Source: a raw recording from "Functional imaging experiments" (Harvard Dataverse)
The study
27 tethered flies expressing GCaMP6s and tdTomato in one mushroom body output neuron type (MBON03, MBON04 or MBON22) were each recorded in five 5-minute trials: alone, before, during, and 1 h and 2 h after a second fly entered the arena. Flies were single- or group-housed (inferred from labels).

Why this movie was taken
It is trial 2 for a group-housed adult female, head-fixed on an air-supported ball, with the second fly in a waiting room, out of sight; the alone trial is the control. Single-plane two-photon imaging of MBON03 (MBON-beta'2mp) neurites; no timed stimulus, walking not shown. Three panels of one field: top, GCaMP6s (green, calcium); middle, GCaMP6s dF/F, black (0 or less) through purple and orange to pale yellow (3.5 or more), F0 being each pixel's 20th percentile; bottom, tdTomato (magenta, calcium-insensitive). 300 frames, 1.00 s apart, 0 to 300.6 s, each a mean of 8 raw frames; 0.311 µm/pixel. Rigidly aligned on tdTomato and smoothed; edges filled by reflection. Focal drift, deformation and bleaching are uncorrected, so changes shared with tdTomato may not be calcium. The authors excluded the first minute because laser onset appeared to affect fluorescence.

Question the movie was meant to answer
Does GCaMP6s signal in MBON03 neurites change during this trial, when and where, and is any change independent of tdTomato?

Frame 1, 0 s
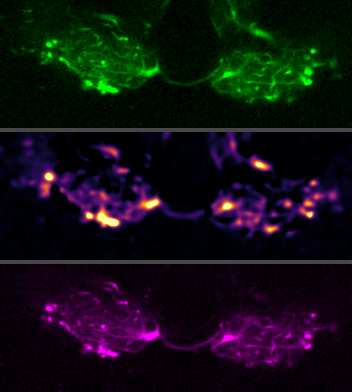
The system is a bilateral pair of mushroom body output neurons, MBON03, whose fine neurites form two mesh-like arbors joined across the midline by a thin commissural process. From other work, MBON03 is glutamatergic: its dendrites sample Kenyon cell axons in the β'2 compartment of the medial lobe, and its axons reach neuropils around the lobes on both sides. Dopamine neurons in that compartment adjust Kenyon cell-to-MBON synapses, so its output can carry learned or state-dependent value. Spiking and synaptic input let in calcium, which brightens GCaMP6s within a fraction of a second and fades over about a second or more; each 1 s frame therefore reports summed activity. The trial probes whether this activity fluctuates before a group-housed fly meets a visitor.

At the start, MBON03 calcium reads above its low baseline in both arbors, most strongly where the commissure joins each arbor and in swellings at the lateral and lower edges, and weakly in the commissure. tdTomato marks most of these sites too, but a process above one arbor is strong in GCaMP6s and barely labelled by tdTomato. Patchy gaps beside the hotspots, plus laser onset, mean that focus or early fluorescence decay could explain part of this elevation, so one frame cannot establish activity.

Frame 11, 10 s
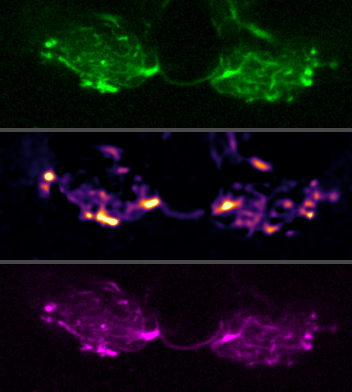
MBON03 shows a brief bilateral elevation at scan onset. GCaMP6s in both meshes rises about 15% within the first second, then sinks to about 3 to 10% below its starting level by 10 s, while tdTomato shows no such rise and drifts down only a few percent. The strongest sites, the two commissural junctions and the lateral and lower-edge swellings, stay elevated in dF/F throughout, so the spatial pattern holds while its level eases.

A rise and fall shared by both arbors but not by tdTomato fits a calcium response to the start of laser scanning, perhaps light or warmth the fly senses, relayed through Kenyon cells. A change in GCaMP6s fluorescence under new illumination could also contribute, though bleaching alone would not produce the initial rise. Focus is changing too: in the arbor across the midline, a branch rising obliquely from the commissural junction becomes clear in both GCaMP6s and tdTomato, so its apparent gain is probably not calcium. The process above that arbor dims, but with so little tdTomato there, focus cannot be excluded.

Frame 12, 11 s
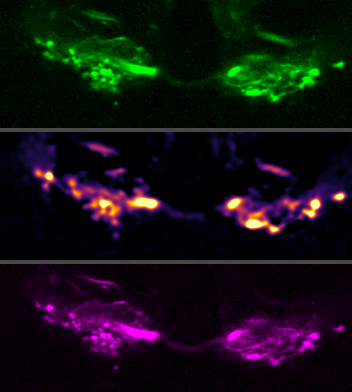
The brain shifts abruptly relative to the imaging plane between 10 and 11 s, so the recording now samples a different depth of the same MBON03 arbors. Within one second, the compact commissural junction of one arbor becomes a long, thick neurite, its fused lower-edge swellings give way to a cluster of bead-like varicosities, and the opposite arbor shows new bright lower-edge segments. tdTomato changes shape and brightness in the same way at each of these sites, whereas calcium entry would brighten GCaMP6s within a fixed anatomy.

The high dF/F therefore mostly reflects thicker neurites replacing dimmer ones at those pixels, and the commissure, fainter in both channels, has probably moved partly out of focus. The processes near the midline above the arbors also fade in GCaMP6s, but they carry too little tdTomato to test. A body or proboscis movement tugging the brain is a plausible cause, though none is visible. A small calcium change could be hidden beneath this shift.

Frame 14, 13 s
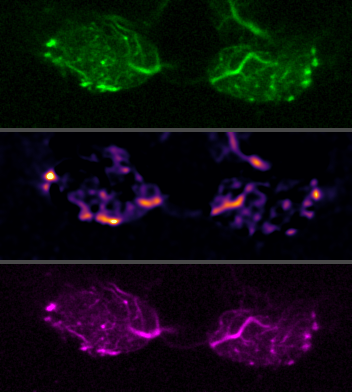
The MBON03 arbors are sampled at another depth again, so the drop in dF/F is not evidence that the neurons fell quiet. At 12 s the brain has only begun to move back: the thick neurite shortens to its medial end while the commissure sharpens, in both GCaMP6s and tdTomato. By 13 s a larger jump has nearly lost the commissure and brought the oblique branch seen clearing at 10 s into full view, suggesting a rebound to that depth or beyond.

This plane shows how MBON03 fills its compartment: a stout neurite enters each arbor medially and divides into a fine, oval mesh, probably dendrites among Kenyon cell axons, with swellings at the lateral and lower edges. tdTomato matches this structure closely, so thinner neurites can explain the lower signal. Only the process descending beside the midline stands out in GCaMP6s, but it occupies new pixels and is barely labelled by tdTomato, leaving its calcium untestable.

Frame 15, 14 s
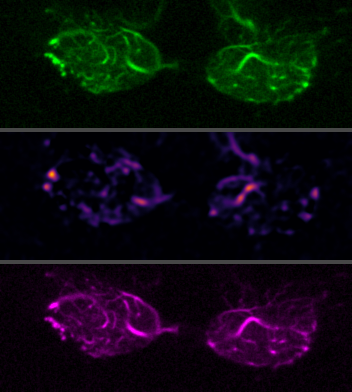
The brain keeps moving through the imaging plane, so MBON03 shows another slice of its arbors rather than a fall in activity. The shift continues in the direction seen at 13 s, favouring travel beyond the 10 s depth over a simple return. The last trace of commissure disappears, a short neurite now points from one arbor toward the midline, and the opposite oblique branch loses its medial segment but keeps its bend. tdTomato repeats each change.

Curved branches now outline both arbors around a finer mesh, probably dendrites wrapping and entering the β'2 compartment. A lateral row of varicosities is bright in GCaMP6s yet mostly low in dF/F, so those pixels are bright for most of the trial; this plane may lie near the usual one, which would itself lower dF/F. The process beside the midline dims in GCaMP6s, but its weak tdTomato still cannot separate calcium decline from defocus.

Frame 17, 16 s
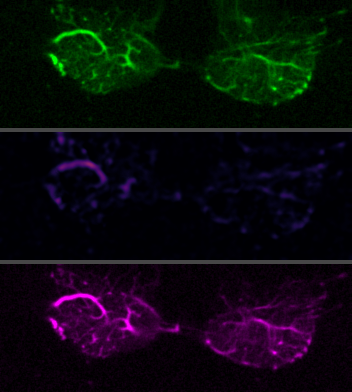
MBON03 still shows no separable new calcium event, because the brain keeps sliding through the imaging plane, mostly between 14 and 15 s and more slowly to 16 s. In the arbor with the lateral row of varicosities, a faint arch fills in from its bright lateral end to become a thick curved branch, and the medial neurite resolves into a branch point. In the opposite arbor, the bent branch loses its medial limb. tdTomato repeats these changes, so the arch's raised dF/F is best read as a thick neurite entering focus.

The arch also suggests that the upper lateral swelling was the cut end of a major branch that arborizes into the finer mesh. A faint thread again runs from the hooked midline stub toward the other arbor, probably commissure. dF/F is low almost everywhere by 15 s. Depth explains most of that fall, but GCaMP6s has also dropped by over a quarter relative to tdTomato since its peak at 1 to 2 s, so the onset elevation has probably run out as well. The midline process fades further in GCaMP6s, still untestable with tdTomato.

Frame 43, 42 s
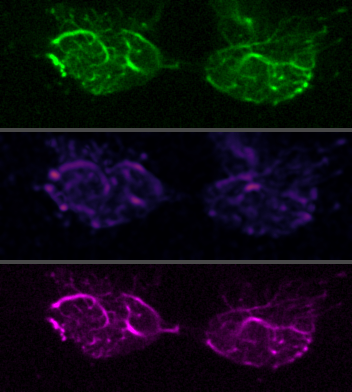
MBON03 now shows its first plausible calcium rise since scan onset, in two steps. The mesh of the arbor with lateral varicosities brightens at 36 to 37 s and eases slightly; then both meshes climb from 40 to 42 s. By 42 s GCaMP6s has gained about a third relative to tdTomato in that arbor since 35 s, and about a fifth in the opposite one since 40 s. The brain has drifted slowly back and forth since 16 s, yet mean tdTomato in the meshes stays within a few percent. Slow decay after laser onset would predict a fall, not this increase.

The brightest spots are less trustworthy. The lower medial neurite, the curved branch above it and the opposite arbor's bend also strengthen in tdTomato, so focus contributes there. The commissural stub, however, gains about a fifth in GCaMP6s with steady tdTomato, so calcium probably also rises in the neurite that leaves the arbor. The process beside the midline brightens, but remains untestable.

A rise on both sides suggests shared Kenyon cell input or a brain-wide state change, perhaps linked to movement, which is not shown.

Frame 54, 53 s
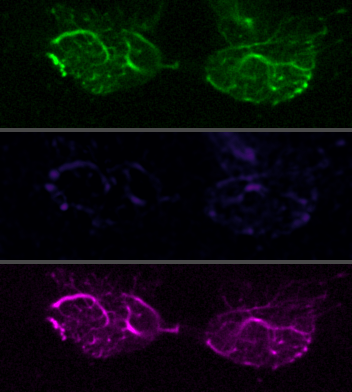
MBON03's plausible calcium rise proves to be a transient lasting several seconds, which subsides by 53 s. The fine mesh stays elevated in both arbors to about 44 s. The arbor with the lateral varicosities then dims and is nearly back to baseline by 48 to 49 s, while the opposite mesh holds through 48 s and fades by 53 s. tdTomato shows no matching general loss, so a fall in calcium is the better reading. The duration suggests sustained or repeated input rather than GCaMP6s decay after a single brief burst.

The staggered fall could mean that the two MBON03 cells receive partly separate drive from Kenyon cells or dopamine neurons on each side, but a slight brain tilt is possible. The thick curved branch supports caution: its peak at 46 s, loss at 49 s and partial return at 53 s are echoed in tdTomato, so focus contributes there. The midline process outlasts the mesh but remains untestable.

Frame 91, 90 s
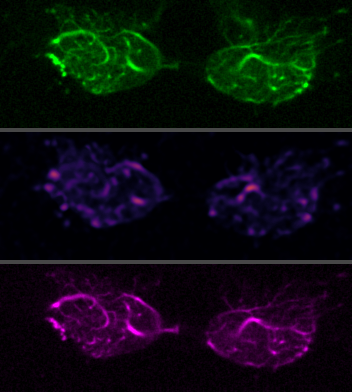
MBON03 produces three bilateral calcium rises in this interval. After lows between 55 and 63 s, the arbor with lateral varicosities stirs first, near 60 s, and both meshes then peak together at 67 to 68 s, with GCaMP6s about 25 to 35% above 63 s. They fall by 74 s, rise again to a smaller peak near 78 s, and sink by 84 to 86 s to their lowest point on the opposite side so far. Both then jump within about 2 s, at 88 to 89 s, and stay high at 90 s, about 40% above 86 s. Mean mesh tdTomato moves by no more than 6% in any of these, so calcium entry is the best reading.

The hottest sites, the lower medial neurite, the curved branch above it and the opposite bend, already stand out at 59 s, when a small brain shift also strengthens parts of them in tdTomato, so depth adds to their dF/F.

Sharp onsets shared by the two arbors favour common input, perhaps Kenyon cells or a change of internal state. The midline process, raised at 59 s, is low at 90 s, but its faint tdTomato-channel signal falls in proportion, so defocus or signal leak could explain the mismatch with the mesh.

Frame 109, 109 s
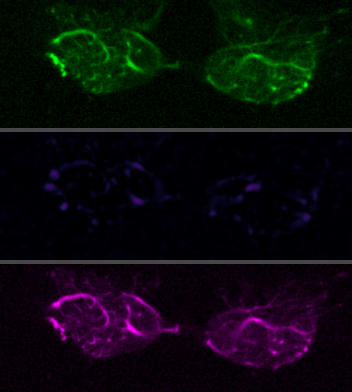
MBON03's bilateral calcium rise becomes the longest so far, then subsides by 109 s. GCaMP6s stays high from 89 s and peaks near 96 s in both arbors, more strongly in the one with lateral varicosities. Its fine mesh remains elevated to about 99 s, while the opposite mesh is already weakening from 98 s. Both are low by 103 s, and the hotspots then fade to 109 s. tdTomato largely keeps its pattern and brightness, so falling calcium is the best reading. The lower medial neurite and opposite bend lose GCaMP6s while still strong in tdTomato, so calcium probably contributed to their earlier peaks too. The commissural stub also peaks in GCaMP6s at 97 to 98 s, suggesting that the change reaches the crossing neurite.

An elevation of about ten seconds implies sustained or repeated input, perhaps from Kenyon cells or a slow behavioural state, rather than one brief burst. The thick arch is less secure: its dF/F appears at 97 to 100 s, vanishes, and faintly returns at 109 s, and tdTomato brightens and dims there in the same way. The midline process is up at 93 to 97 s and again at 103 s, out of step with the mesh, and still untestable.

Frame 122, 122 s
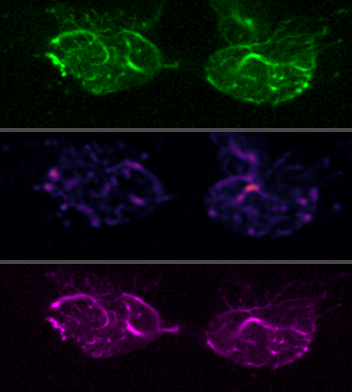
MBON03 enters another bilateral calcium rise, with two peaks. GCaMP6s begins to climb at 113 s and both arbors jump near 114 to 115 s, but the brain moves at that moment: tdTomato weakens in the thick arch and strengthens in the opposite bend, which inflates the hotspots. By 117 s the anatomy has returned, yet GCaMP6s stays above its 109 s level on both sides. After a slight dip at 118 s, both meshes brighten again, the opposite one filling in diffusely, and peak at 121 to 122 s. Between 112 and 121 s GCaMP6s gains about a third in each arbor while tdTomato changes by about 2%. Calcium entry into fine neurites is therefore the best reading.

The two arbors now respond almost equally, whereas the arbor with lateral varicosities was stronger at 96 s. The left-right balance is thus not fixed; shared input with varying side-specific drive, perhaps from Kenyon cells, would fit.

The midline process above the opposite arbor rises as well, but its faint tdTomato-channel signal rises with it, so defocus or signal leak cannot be separated from calcium.

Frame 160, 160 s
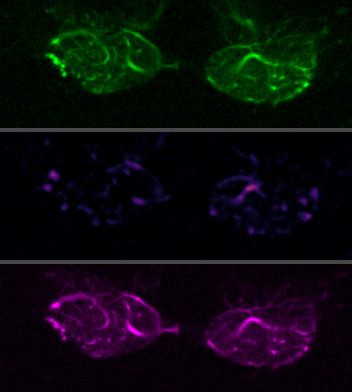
MBON03's rise subsides by about 127 s, and two further bilateral rises follow, each stronger on a different side. From 128 s GCaMP6s climbs again, peaking near 132 s: about a third above 127 s in the arbor with lateral varicosities, but only about 15% in the opposite one. Both return to a low by 136 to 141 s. At 143 to 144 s the balance reverses: the opposite mesh fills diffusely and gains about 40% relative to tdTomato, the other about 30%, and both fall within some 5 s. A much weaker rise near 156 s reaches both sides before they settle toward 160 s. tdTomato nearly keeps its pattern throughout, so calcium entering and leaving is the best reading. A switch of the stronger side within 12 s suggests that shared drive is combined with input particular to each cell, perhaps from Kenyon cells.

The bend, lower medial neurite and edge swellings stay raised in dF/F even at 160 s. Such fixed hotspots probably reflect a baseline taken partly from other depths, rather than continuous firing.

The midline process above the opposite arbor peaks with its mesh near 145 s and is nearly gone by 160 s, but its tdTomato-channel signal does the same, so this is not secure calcium.

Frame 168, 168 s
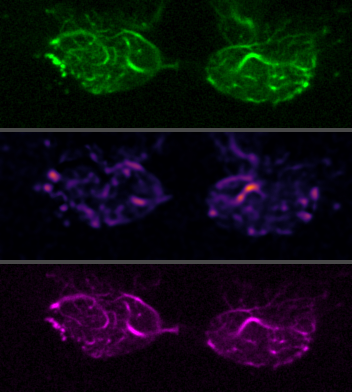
MBON03 probably begins another bilateral calcium rise. GCaMP6s drifts slightly lower to 163 s, then turns upward at 164 s, and by 168 s dF/F has spread through the fine mesh of both arbors and into the processes above them. GCaMP6s gains about 40 to 50% against 5 to 8% in tdTomato, so calcium entry into fine neurites is the best reading.

The rise has two parts. The opposite arbor leads, its mesh and bend jumping by 165 s, while a lateral branch beyond the bend and the thick arch weaken in tdTomato, so a small brain shift probably inflates that step. Both meshes keep filling at 167 to 168 s as the bend eases, which focus on the bend cannot explain.

Small varicosities outside both lateral edges also emerge in GCaMP6s with little tdTomato, and the midline process rises with the mesh this time. Such broad involvement suggests shared Kenyon cell drive or a state change engaging both cells, though weak tdTomato leaves those outlying neurites unproven.

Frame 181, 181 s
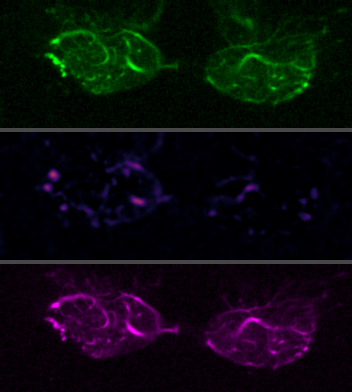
MBON03's calcium rise peaks on one side and then the other, and by 181 s has largely subsided. The opposite arbor leads: its mesh is highest near 169 s and is fading by 172 s. The arbor with lateral varicosities holds a plateau, then brightens further, with a diffuse GCaMP6s gain through its fine mesh that peaks at 174 to 175 s, about 6 s after its partner. At that moment the opposite mesh is still modestly raised, reaching its low at 177 to 178 s, and the later arbor falls to near baseline by 180 s. tdTomato keeps nearly the same pattern throughout, so calcium is the best reading.

The transient near 44 to 46 s peaked and ended in the reverse order, so the two arbors have no fixed lead. Partly independent drive to the two cells, from Kenyon cells or local dopamine modulation, would explain this better than purely shared input, although subtle brain tilt remains possible.

The midline process outlasts the opposite mesh, then fades, while its counterpart above the other arbor is faintly raised at 181 s despite that mesh's decline. These processes again only partly follow the mesh, and weak tdTomato leaves them unproven.

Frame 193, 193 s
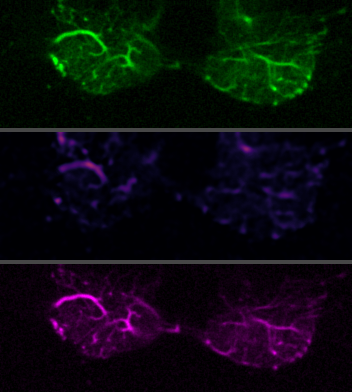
MBON03 probably begins another bilateral calcium rise between 189 and 193 s, after a brain shift resets the view. At 183 s both arbors' hotspots surge, but tdTomato also changes, with the thick arch fading and the opposite bend lengthening. By 185 s the shift has reversed past its start: the arch is thick, the lower medial neurite has become a branch point, and the bend gives way to a forked lateral branch. This resembles the 16 s depth, so lower dF/F at 185 s cannot be read as silence. The bend's disappearance here supports the idea that a baseline drawn from other depths kept it artificially high.

The anatomy then holds. From 189 s GCaMP6s rises first in the arbor with lateral varicosities, and about 2 s later in the opposite one, which then overtakes it and by 193 s is filled diffusely. The gains since 188 s are about 27% and 41%, while tdTomato changes by 2% or less, favouring calcium entry, perhaps from stronger Kenyon cell drive on the opposite side. The opposite midline process rises too, but remains weakly controlled.

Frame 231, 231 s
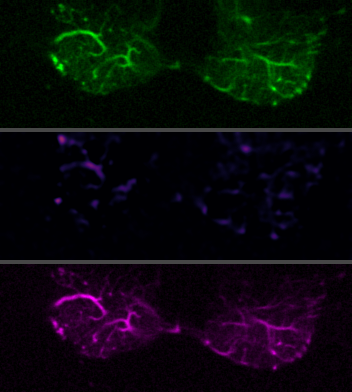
MBON03 calcium eases after 193 s and then goes through two more bilateral rises. Both meshes recover from a shallow low near 197 to 200 s to a peak near 205 s, fall to about 212 to 217 s, and rise most strongly to 223 to 224 s, when GCaMP6s is about 33% and 44% above its 213 s level with tdTomato only 2 to 3% higher. The arbor with lateral varicosities drops first, back to its low by 229 to 230 s, while the opposite mesh holds until about 228 s and is still easing at 231 s. Changing calcium is the best reading, although a brief brain shift at 218 to 219 s makes the start of the larger rise less certain. The repeated recoveries argue against bleaching, and probably reflect intermittent shared Kenyon cell drive or a fluctuating internal state, with side-specific input setting how long each arbor stays active.

The opposite midline process again departs from the mesh, nearly disappearing by 218 s and strengthening at 231 s as the mesh falls. Its faint tdTomato-channel signal follows the same course, so movement or signal leak explains this as well as local calcium. The thick arch stays raised even when the mesh is low, consistent with a baseline drawn from other depths.

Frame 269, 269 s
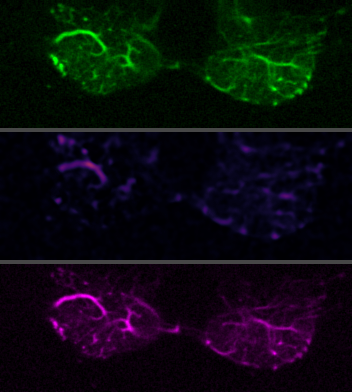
MBON03 keeps fluctuating, and the two arbors now move less closely together. The opposite mesh rises to about 243 to 244 s and is near baseline by 250 s. It then peaks near 256 s, while the arbor with lateral varicosities peaks about 2 s later, equally strongly, and stays raised to 260 s after its partner has fallen. Both are low by about 263 to 264 s. The opposite mesh then rises by about a third to 268 s and is still filled diffusely at 269 s, with only a weak gain on the other side. tdTomato in the meshes changes by 2% or less during the 256, 258 and 268 s rises, so calcium entering and leaving fine neurites is the best reading, probably as Kenyon cell drive waxes and wanes with a changing side bias.

The interval from 234 to 241 s is less secure: the lower medial neurite lengthens in both channels, then shortens into a branch point, so a depth shift contributes to the uneven dF/F. A smaller shift at 265 s accompanies the start of the last rise, but the rise persists once the anatomy returns at 266 s.

The opposite midline process rises and falls roughly with its mesh from 244 to 269 s, though its tdTomato-channel signal leaves this unproven.

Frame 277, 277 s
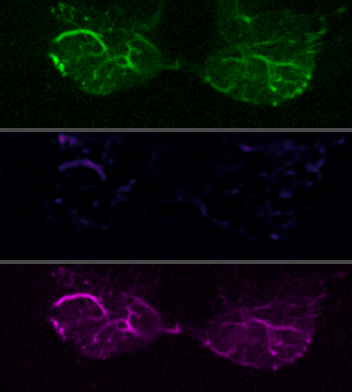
MBON03's latest calcium rise collapses within about 3 to 5 s. The opposite arbor's diffuse mesh signal thins at 270 s, is mostly gone by 272 s and is near baseline at 274 s, while tdTomato holds its pattern. Falling calcium is therefore the best reading, at a speed compatible with GCaMP6s decay once Kenyon cell drive weakens. The thick arch also loses GCaMP6s while still strong in tdTomato, so baseline and focus do not fully explain its earlier dF/F: calcium contributes there too, and some decline probably reaches both cells.

The brain then shifts from 275 s and is clearly displaced at 276 s, reshaping both arbors in both channels. By 277 s the anatomy has returned to that of 269 to 274 s, including the branch point of the lower medial neurite, while the meshes remain close to their low level. The opposite midline process, which faded with its mesh, and nearby upper processes are faintly raised again; tdTomato in the upper processes rises with them, so focus is the likelier explanation.

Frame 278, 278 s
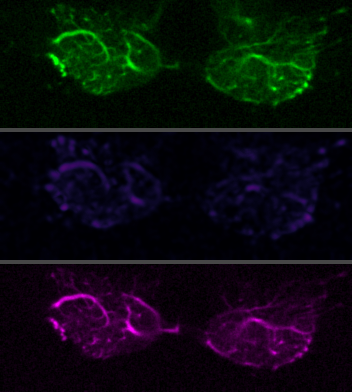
MBON03 probably begins a new calcium rise in both arbors, although the brain also shifts again. Between 277 and 278 s the imaging plane returns to the depth of the 276 s movement, not to the earlier one. In the arbor with lateral varicosities, the lower medial neurite becomes a plain thick segment and the curved branch above it sharpens; in the opposite arbor, the bend and its lateral continuation form a clearer neurite. tdTomato repeats each change, so much of the new dF/F at the lower medial neurite and bend is focus.

The faint, even gain through both meshes is different. Compared with 276 s, when tdTomato shows nearly the same anatomy, GCaMP6s is about 29% higher in the arbor with lateral varicosities and 21% higher in the opposite one, while tdTomato is only 3% higher. Renewed calcium entry, perhaps from shared Kenyon cell drive or arousal around the movement, is therefore the best reading, though one frame cannot show its duration. The opposite midline process keeps visible GCaMP6s, but its local dF/F weakens as the depth changes.

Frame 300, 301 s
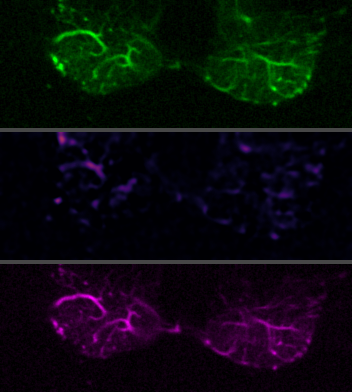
MBON03 ends the trial with three more calcium rises whose side bias keeps changing. The bilateral rise seen at 278 s peaks at 279 s and fades toward 286 s, persisting while the brain shifts back by 280 to 281 s, when the lower medial neurite is again a branch point and the opposite bend gives way to a forked branch. At 287 to 288 s the arbor with lateral varicosities rises again, by about a fifth, with about half that gain on the other side. From 291 s the opposite mesh climbs in turn, fills diffusely by 293 to 295 s and remains raised, only slightly lower, at 301 s. The other mesh follows less steadily, peaking near 297 s. In this last phase tdTomato changes by about 4% at most, so calcium entry, perhaps from Kenyon cell drive that favours one cell and then the other, is the best reading. The hot arch and branch point mostly reflect depth.

The opposite midline process rises from 290 s and stays bright, but its faint tdTomato-channel signal rises too.

Across the trial, MBON03 therefore shows intermittent, tdTomato-independent rises with varying side bias, but nothing here ties them to the hidden fly.

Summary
MBON03 neurons collect Kenyon cell input through fine dendritic meshes in the β'2 compartment on each side of the brain. There is one MBON03 per hemisphere, with dendrites opposite its cell body [PMC4273437], so the two arbors belong to two cells. Dopamine neurons of β'2 and γ5 can activate this wake-promoting MBON group [PMC4637407].

At scan onset, GCaMP6s rose about 15% in 1 s and then decayed without a matching tdTomato change. The same fly's alone and during trials show a similar onset change, so it probably follows the laser. The brain then moved through the imaging plane (11 to 16 s), and depth explains most of the high initial dF/F. From about 37 s, MBON03 showed repeated calcium rises of roughly 10 to 50%, lasting 3 to 15 s. They peaked near 45, 67, 78, 96, 121, 132, 144, 169 to 175, 193, 205, 223, 256 to 258, 268, 279, 287 and 293 s, with weaker ones between. Most involved both arbors, but strength and timing shifted between sides. Brain movements near 114, 164, 183 to 185, 218, 234 to 241, 265 and 276 to 279 s inflated or obscured some changes.

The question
Yes, with limits. GCaMP6s in the fine meshes changed repeatedly with little matching tdTomato change: after 16 s, GCaMP6s varied by about 9 to 14% at each depth, against 2 to 3% for mesh tdTomato. Depth inferred from tdTomato shape explained only about 7 to 14% of the mesh variance. The clearest cases are 86 to 90, 112 to 121, 139 to 144, 188 to 193 and 263 to 272 s. The two arbors were correlated (0.77 before 183 s, 0.54 after). Changes at hotspots during brain movements are not secure calcium events. In the alone trial, mesh fluctuations after 60 s were about as large (standard deviation about 11% in both) and as frequent (13 to 15 peaks per arbor, against 14), so this fly gives no sign that the hidden visitor altered them.

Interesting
1. The arbors trade dominance: the opposite one outlasts its partner near 46 and 228 s, is weaker at 132 s, stronger at 144 s, and peaks about 6 s earlier at 169 s. The two cells may combine shared input with side-specific Kenyon cell or dopamine drive, or with inhibition from MBON11, which synapses onto MBON03 dendrites [PMC7909955]. Confidence is moderate, since brain tilt could contribute. Volumetric imaging with GCaMP6s/tdTomato ratios per arbor, with MBON11 silenced, would test this.

2. The process beside the midline has strong GCaMP6s, and its faint tdTomato-channel signal follows it closely (correlation about 0.9), at about a tenth of its size. Its swings are therefore not independent of that channel: it may move in depth, or the signal may be GCaMP6s leaking into the red detector. It could be an axonal branch, another neuron in the driver line, or autofluorescent tissue. Confidence in any identity is low. Single-cell labelling and a spectrally separate marker would distinguish these.

3. Some rises start with brain movements (114, 164, 219, 265, 278 s). Across the trial the link is weak (correlation about 0.17 at 0 to 1 s, above time-shifted controls), and 14 of 20 fast upward steps had no large movement within 1 s. Movement or arousal might recruit MBON03, or depth changes might mimic recruitment. Confidence is low. Synchronised walking and proboscis video with volumetric imaging would test it.

